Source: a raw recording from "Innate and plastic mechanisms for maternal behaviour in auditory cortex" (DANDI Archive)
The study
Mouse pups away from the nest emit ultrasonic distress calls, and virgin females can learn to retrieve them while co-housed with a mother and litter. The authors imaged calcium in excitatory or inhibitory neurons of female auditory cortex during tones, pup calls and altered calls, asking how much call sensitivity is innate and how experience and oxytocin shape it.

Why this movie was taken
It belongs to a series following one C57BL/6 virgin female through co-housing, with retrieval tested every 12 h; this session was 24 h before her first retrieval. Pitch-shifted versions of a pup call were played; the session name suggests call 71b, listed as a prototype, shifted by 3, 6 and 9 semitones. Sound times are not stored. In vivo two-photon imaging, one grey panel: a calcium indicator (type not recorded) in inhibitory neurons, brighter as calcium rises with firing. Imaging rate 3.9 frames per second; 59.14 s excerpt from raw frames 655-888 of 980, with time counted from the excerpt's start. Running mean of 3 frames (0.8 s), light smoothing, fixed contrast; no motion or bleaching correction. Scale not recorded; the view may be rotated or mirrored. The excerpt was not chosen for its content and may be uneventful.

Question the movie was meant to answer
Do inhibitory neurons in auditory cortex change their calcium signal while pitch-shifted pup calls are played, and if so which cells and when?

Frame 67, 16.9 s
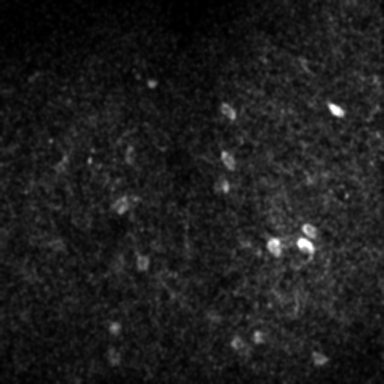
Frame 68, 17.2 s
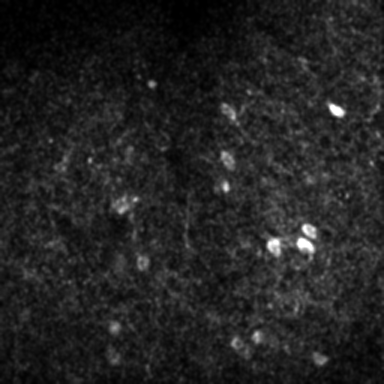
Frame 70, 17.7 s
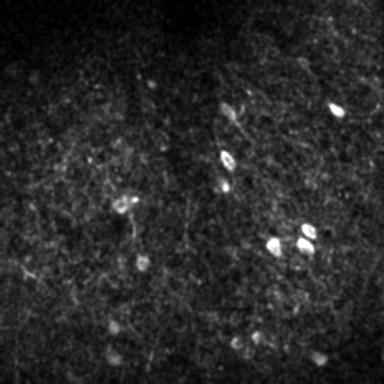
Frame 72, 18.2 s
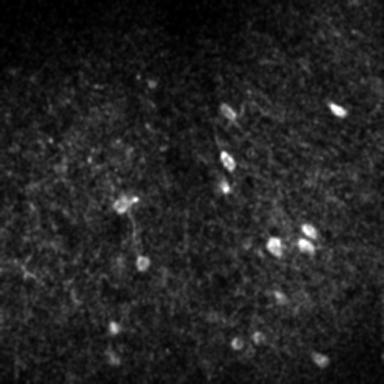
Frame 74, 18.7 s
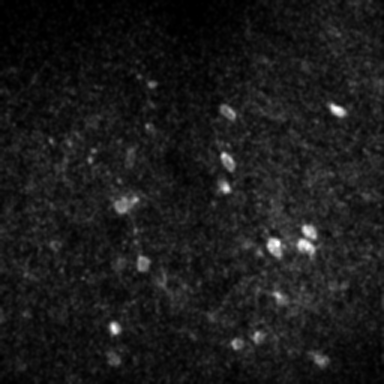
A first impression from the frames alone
The same ensemble of interneurons and neurites is recruited twice, in a similar order. Seen: near 17.7 s and again near 48.4 s, diffuse signal rises and ebbs within about two seconds. Both times the mid-field process lights and fades early, the clumped cell, ring-shaped cell and lower central-pair cell fill, and the branched process near the left edge lights late. The right plump cell and right-hand lower-centre cell barely join either time. Inference: a fixed subnetwork, shared afferent or state signal engages inhibitory cells selectively. A repeated order across somata and neurites says more than a simple synchronous flash. Sound, arousal and movement remain unseparated, and two events are few.

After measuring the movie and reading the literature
Two matching interneuron bursts follow a shared beat
Two brief flashes in which the same 8 of 20 measured inhibitory-cell spots brightened are real and fall on a 10-second beat shared with other recordings, so they are probably ordinary responses to the played sounds, and their apparent firing order was not shown and could partly come from line-by-line scanning.

What could not be tested comes first: the sound times, the pitch in each slot and the animal's movement are missing, and this excerpt holds only two large events. The repeated firing order, the reader's most interesting claim, was tested and not shown.

Twice in this minute, inhibitory cells in one mouse's auditory cortex lit up with a mesh of fine processes. Both flashes are real: the field brightened by 91% and 83%, against at most 25% elsewhere, with no focus change or image jump. Eight of 20 measured spots rose both times, and none rose in only one. The recruitment profiles match at 0.91; the best of 867 quiet-moment pairs reached 0.73. The match does not depend on how surrounding glow is subtracted.

The peaks lie exactly 120 frames apart, both at one phase of a 40-frame, 10.24-second beat counted from the start of the raw recording. Four other movies, taken without this one, pick out the same phase (p=0.0004). The beat is clear in two of them (six of six and four of five slots), weak in two and absent from a fifth, which used a different sound set. I infer that the beat is the sound schedule and that the flashes are sound responses. That both followed the same pitch is a guess, since a spacing of three slots arises by chance one time in five.

Several measurements speak against a sound-specific ensemble. In this mouse's other movies, an on-beat event recruits only one of the eight members, whereas two off-beat events recruit five and six, and one starting before its slot recruits seven. The lower pair cell joins none of the four. The four smaller on-beat responses here have different cell profiles. A commonly co-active group that a sound sometimes ignites, as in the all-or-none responses known from mouse auditory cortex (PMC8186908), fits as well as pitch preference. Sound-triggered movement is also open.

As for order, cells and processes share no significant sequence (0.42, p=0.19, n=11). The right side brightens before the left in five of six movies, along one axis and near the lag that line scanning within a 0.256-s frame would give. Noise texture agrees in the same five; NV43 shows neither. The scan axis is not recorded, and the lag in this mouse exceeds the prediction, so a small neural part remains possible. The running mean blurs onsets further, but could not create the bursts or the beat.

The source paper could not be opened; its abstract shows call-evoked inhibitory responses are its subject. This is a known kind of response.

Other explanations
(1) Spontaneous or arousal burst of a commonly co-active group, on the beat by coincidence. For: off-beat events recruit 5 and 6 of 8 members. Against: both peaks on the shared phase. About 12%. 
(2) State-dependent, all-or-none gating of a sound response instead of pitch preference. For: known in mouse auditory cortex (PMC8186908); off-beat recruitment of the same cells. Against: spacing of three, weak. About 50% as the reason these 2 of 6 slots are large. 
(3) Sound-triggered startle or movement that drives the cells. Not testable without behaviour data; registered shifts stay small. About 15%, overlapping with (2). 
(4) Focus change exposing the same structures. Against: local structure 0.95-0.97, 12 of 20 ROIs not recruited, neuropil up 83-91%. About 1%. 
(5) Neuropil contamination. Against: rho 0.90-0.91 at subtraction coefficients 0-1.3. About 2%. 
(6) A biological firing sequence. For: the lag in NV25 (0.28-0.45 frame per 96 px) exceeds the raster prediction of 0.25. Against: soma order not significant; same axis in 5 of 6 movies. About 10%. 
(7) Raster timing makes right lead left. For: axis, size and column noise in 5 of 6 movies. Against: NV43 shows neither; the scan axis is not recorded. About 75% as the main part of the gradient.

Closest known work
Nearest: PMC8186908 (opened at passages). Same: stochastic all-or-none population responses to repeated sounds in mouse auditory cortex, with discussion of ensembles recapitulating spontaneous patterns. Differs: anaesthetised, wide-field, not restricted to interneurons, pure tones. Left as new: only that, in one mouse, 8 of 20 inhibitory-cell ROIs repeat in 2 of 2 large on-beat events and most recur in off-beat events. 
PMC6338468 (opened at passages): whole-field neuropil flashes in cholinergic interneurons, preceding somata. Differs: striatum, freely moving, microendoscope. 
PMC4460767 (opened at passages): tone responses of VIP and PV cells in mouse A1. Differs: single-cell loose patch. 
PMC8387235 (opened at passages): pup-call responses in virgin auditory cortex during co-housing. Differs: single units and photometry. 
PMC4697675 (search abstract only): few discrete population states for sounds in auditory cortex. Differs: a model.

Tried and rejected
Tests needed but impossible here: alignment to recorded sounds, pitch labels, all 24 slots, unaveraged frames, behaviour video. 
Run: focus and motion, rejected. Biological order, not supported; difference images match best at equal times (0.55-0.56), but two bursts that grow and fade together give that too. Every third slot large in NV25: slots 6 and 9 of 781 looked right, but the slot-9 event starts before its slot and slot 6 recruits 1 of 8 members, so dropped. Beat in main+781 alone p=0.076; in 781+EV31 p=0.22; in 768 none. Left-right lag in quiet stretches was too noisy to decide. My first report said column noise exceeds row noise in all movies tested; frame-wise, NV43 fails, so now 5 of 6. It also said the ring cell recurs in all 3 large off-slot events; it is 2 of 3. 
Processing: the 3-frame running mean blurs onsets and limits any order claim, but it cannot create two bursts 30 s apart or the 40-frame beat. The 59-s excerpt limits the count to 2 events. Fixed contrast and the gamma were undone; about 0.02% of pixels saturate.

